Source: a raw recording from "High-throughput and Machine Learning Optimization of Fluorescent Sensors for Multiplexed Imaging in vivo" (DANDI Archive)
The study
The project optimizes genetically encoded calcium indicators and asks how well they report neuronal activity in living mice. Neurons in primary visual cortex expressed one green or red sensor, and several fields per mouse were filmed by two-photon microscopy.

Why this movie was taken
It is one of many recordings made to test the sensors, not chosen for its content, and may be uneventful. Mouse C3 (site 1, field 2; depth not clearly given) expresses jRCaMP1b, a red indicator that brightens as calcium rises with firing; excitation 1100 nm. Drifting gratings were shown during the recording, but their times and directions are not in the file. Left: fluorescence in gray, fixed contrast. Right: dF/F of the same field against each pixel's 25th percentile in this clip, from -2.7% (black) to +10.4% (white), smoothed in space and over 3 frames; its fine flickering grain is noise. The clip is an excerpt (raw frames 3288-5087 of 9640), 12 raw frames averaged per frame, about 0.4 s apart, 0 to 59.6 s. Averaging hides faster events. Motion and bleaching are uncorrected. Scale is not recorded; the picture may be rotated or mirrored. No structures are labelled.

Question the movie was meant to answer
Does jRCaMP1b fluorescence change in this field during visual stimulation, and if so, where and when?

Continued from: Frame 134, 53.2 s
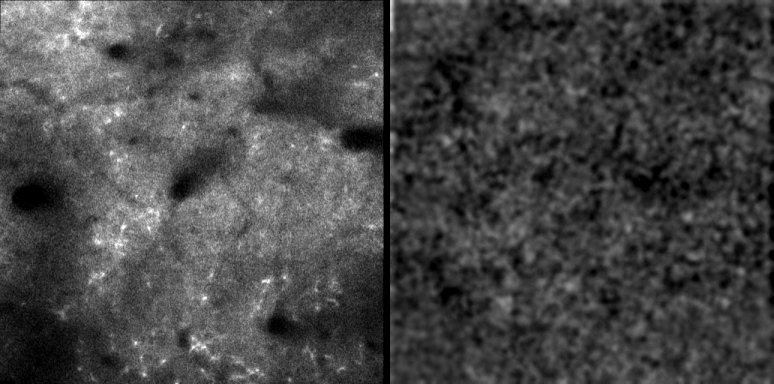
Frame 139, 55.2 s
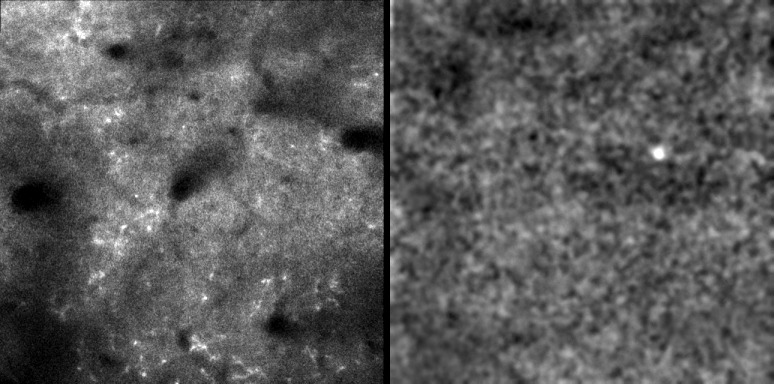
A single neuron between the central and border vessels probably starts firing as the neuropil leaves its quiet period. Its focus is absent through 54.4 s, distinct at 54.8 s and at the top of the dF/F range by 55.2 s. It stays in place, lacks a paired dark flank and matches no obvious bright speck, so calcium entry explains it better than sideways movement. The 3-frame smoothing makes its exact onset uncertain, and it has yet to persist. It coincides with the 24 s focus to well within a cell's width and has the same size, so it is probably the same cell body or thick dendrite, responding again about 31 s later.

The wider neuropil is lowest around 53.6 s and gains about 2%, mostly after 54.4 s, once more about 8 s after the previous rise. Tissue just below the focus stays relatively dark, so the neuron is not simply riding on a broader rise in its territory. The opposite border vessel lags again, placing the gain in sensor-bearing tissue. Shared input could cause it, and the tissue stays in register, so movement is not needed to explain it. Visual drive remains unproven without stimulus times.

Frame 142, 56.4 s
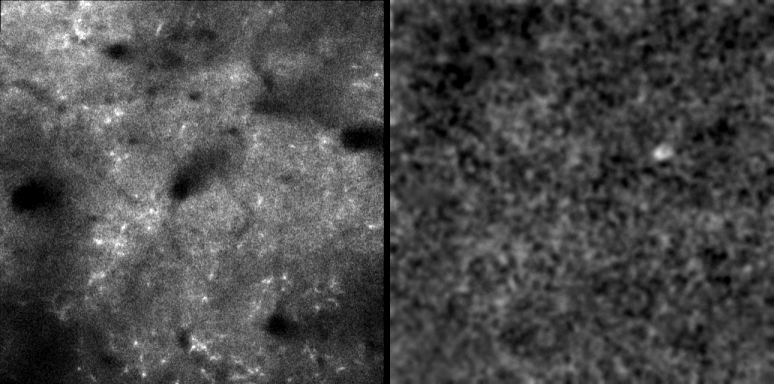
The neuron between the central and border vessels keeps its calcium raised for about another second and then begins to clear it, which answers my doubt about persistence. Its focus saturates dF/F at 55.6 s, stays bright at 56.0 s and is clearly weaker by 56.4 s, though still well above its surroundings. A dimmer lobe appears on the border-vessel side at 55.6 s and outlasts the first, so that by 56.4 s the two are almost equal. Together the lobes are about as wide as a cell body, so they could be two parts of one soma around its nucleus, or a soma and an adjacent dendrite clearing at a different rate. The tissue stays in register, so displacement of one source does not explain the lobe.

The wider neuropil is steady to 55.6 s, then loses about 1.5% by 56.4 s, so its shared rise was shorter than earlier ones. Shared calcium clearance fits, and the capillary beside the central vessel does not change contrast, so a depth shift is not indicated. The focus outlasting this dimming supports local activity, not proven visual drive.

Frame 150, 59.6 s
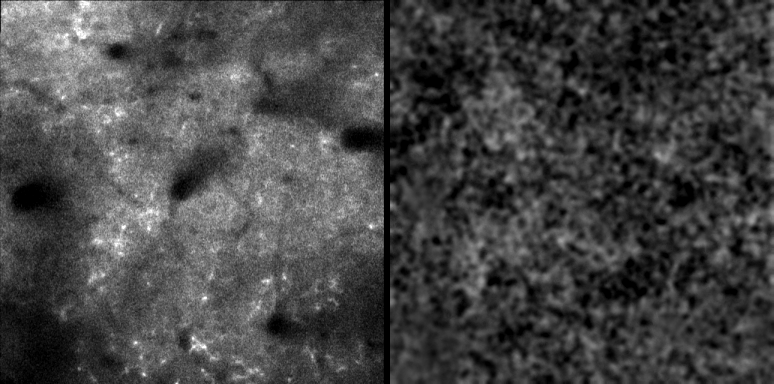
The neuron between the central and border vessels probably clears its calcium and then fires again. Its focus is faint at 56.8 s and nearly gone by 57.6 s, returns at 58.0 s, reaches the top of the dF/F range at 58.4 s and is weak and diffuse by 59.2 s. The second response occupies the same place as a single compact spot. It comes only about 3 s after the first, much as the paired sites near the lower vessel fired twice between 39 and 42.5 s, so both may be parts of one longer response to the same drive. With its 24 s response, this site has now been active three times.

The wider neuropil brightens only slightly at 58.0 to 58.4 s, then dims. Neuropil on the far side of the central vessel stays faintly raised to 59.6 s, perhaps from slower calcium clearance. The coarser grain at the end probably reflects less temporal smoothing.

Over the clip, jRCaMP1b reports local activity at several cell-sized sites, probably cell bodies, and in a broader patch below the border vessel, on top of a neuropil rhythm of about 8 s. Without grating times, visual drive is plausible rather than proven.

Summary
Neurons of visual cortex fill this field with jRCaMP1b, as unresolved axons and dendrites and as faint ring-like profiles with dark centres, probably cell bodies with sensor-free nuclei. Firing admits calcium, which binds the sensor and brightens it; pumping and buffering then dim it. Two kinds of change occurred.

The whole neuropil rose and fell by 2 to 5%, with steep rises near 6.8, 14.8, 22.8, 30.8, 38.8, 46.8 and 54.8 s and quiet lows between (43.6 s is typical). The bright start was already falling to a normal low by 3 s, so it looks like the end of an earlier rise rather than bleaching. The tissue stayed in register to far less than a cell's width, and capillary contrast did not follow brightness.

Cell-sized sites also brightened locally by 10 to 25%, probably as neurons fired. Sites beside the lower vessel, at the lower specks and nearer the central vessel were active at 7-11 s and again at 39-43 s. A site between the border and lower vessels was active at 15-18 s and, weakly, at 47-49 s. One between the central and border vessels was active at 24, 55 and 58 s. A broader patch below the border vessel rose from about 3 to 7 s and again from 28 to 32 s.

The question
Largely answered for where and when; the link to vision is probable, not proven. jRCaMP1b fluorescence changes across the neuropil and, much more strongly, at the sites above. In published work with this sensor each trial was 4 s of grey then 4 s of grating, with eight directions shown five times (PMC4846379). This recording's 9640 raw frames divide exactly into 40 trials of about 8.03 s. If that design was used, gratings began near 6.9, 14.9, 23.0, 31.0, 39.0, 47.0 and 55.1 s, within half a second of every shared rise. Three other recordings of this mouse rise at a similar point in the same assumed cycle. The cell-sized sites fired mainly in these grating periods. The patch below the border vessel began before them, so it is not clearly stimulus-driven. Movement explains the rises poorly. Blood volume is not excluded, but in other V1 work gratings lowered the fluorescence of a calcium-insensitive protein (PMC12119086), opposite to the change here.

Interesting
1. The shared rises recur every 8 s, as a repeated grating would drive them. I am confident of the rhythm and fairly confident of visual drive. Test with the stimulus log, grey-screen periods and a calcium-insensitive fluorophore.

2. Several cell-sized sites responded twice about 31 to 32 s apart, four cycles, and stayed quiet in most cycles between. If direction advanced in order by 45 degrees, four cycles later is the opposite direction at the same orientation, so these could be orientation-tuned neurons. The order of directions is unknown and each site repeats only once, so confidence is moderate. Test with tuning curves from all 40 trials.

3. Two separated sites near the lower vessel rose and fell together in both periods, and fired twice about 3 s apart in the second. As each looks like a cell body, shared input or similar tuning is likelier than branches of one cell. Confidence is moderate; test by correlation across many trials and faster imaging.

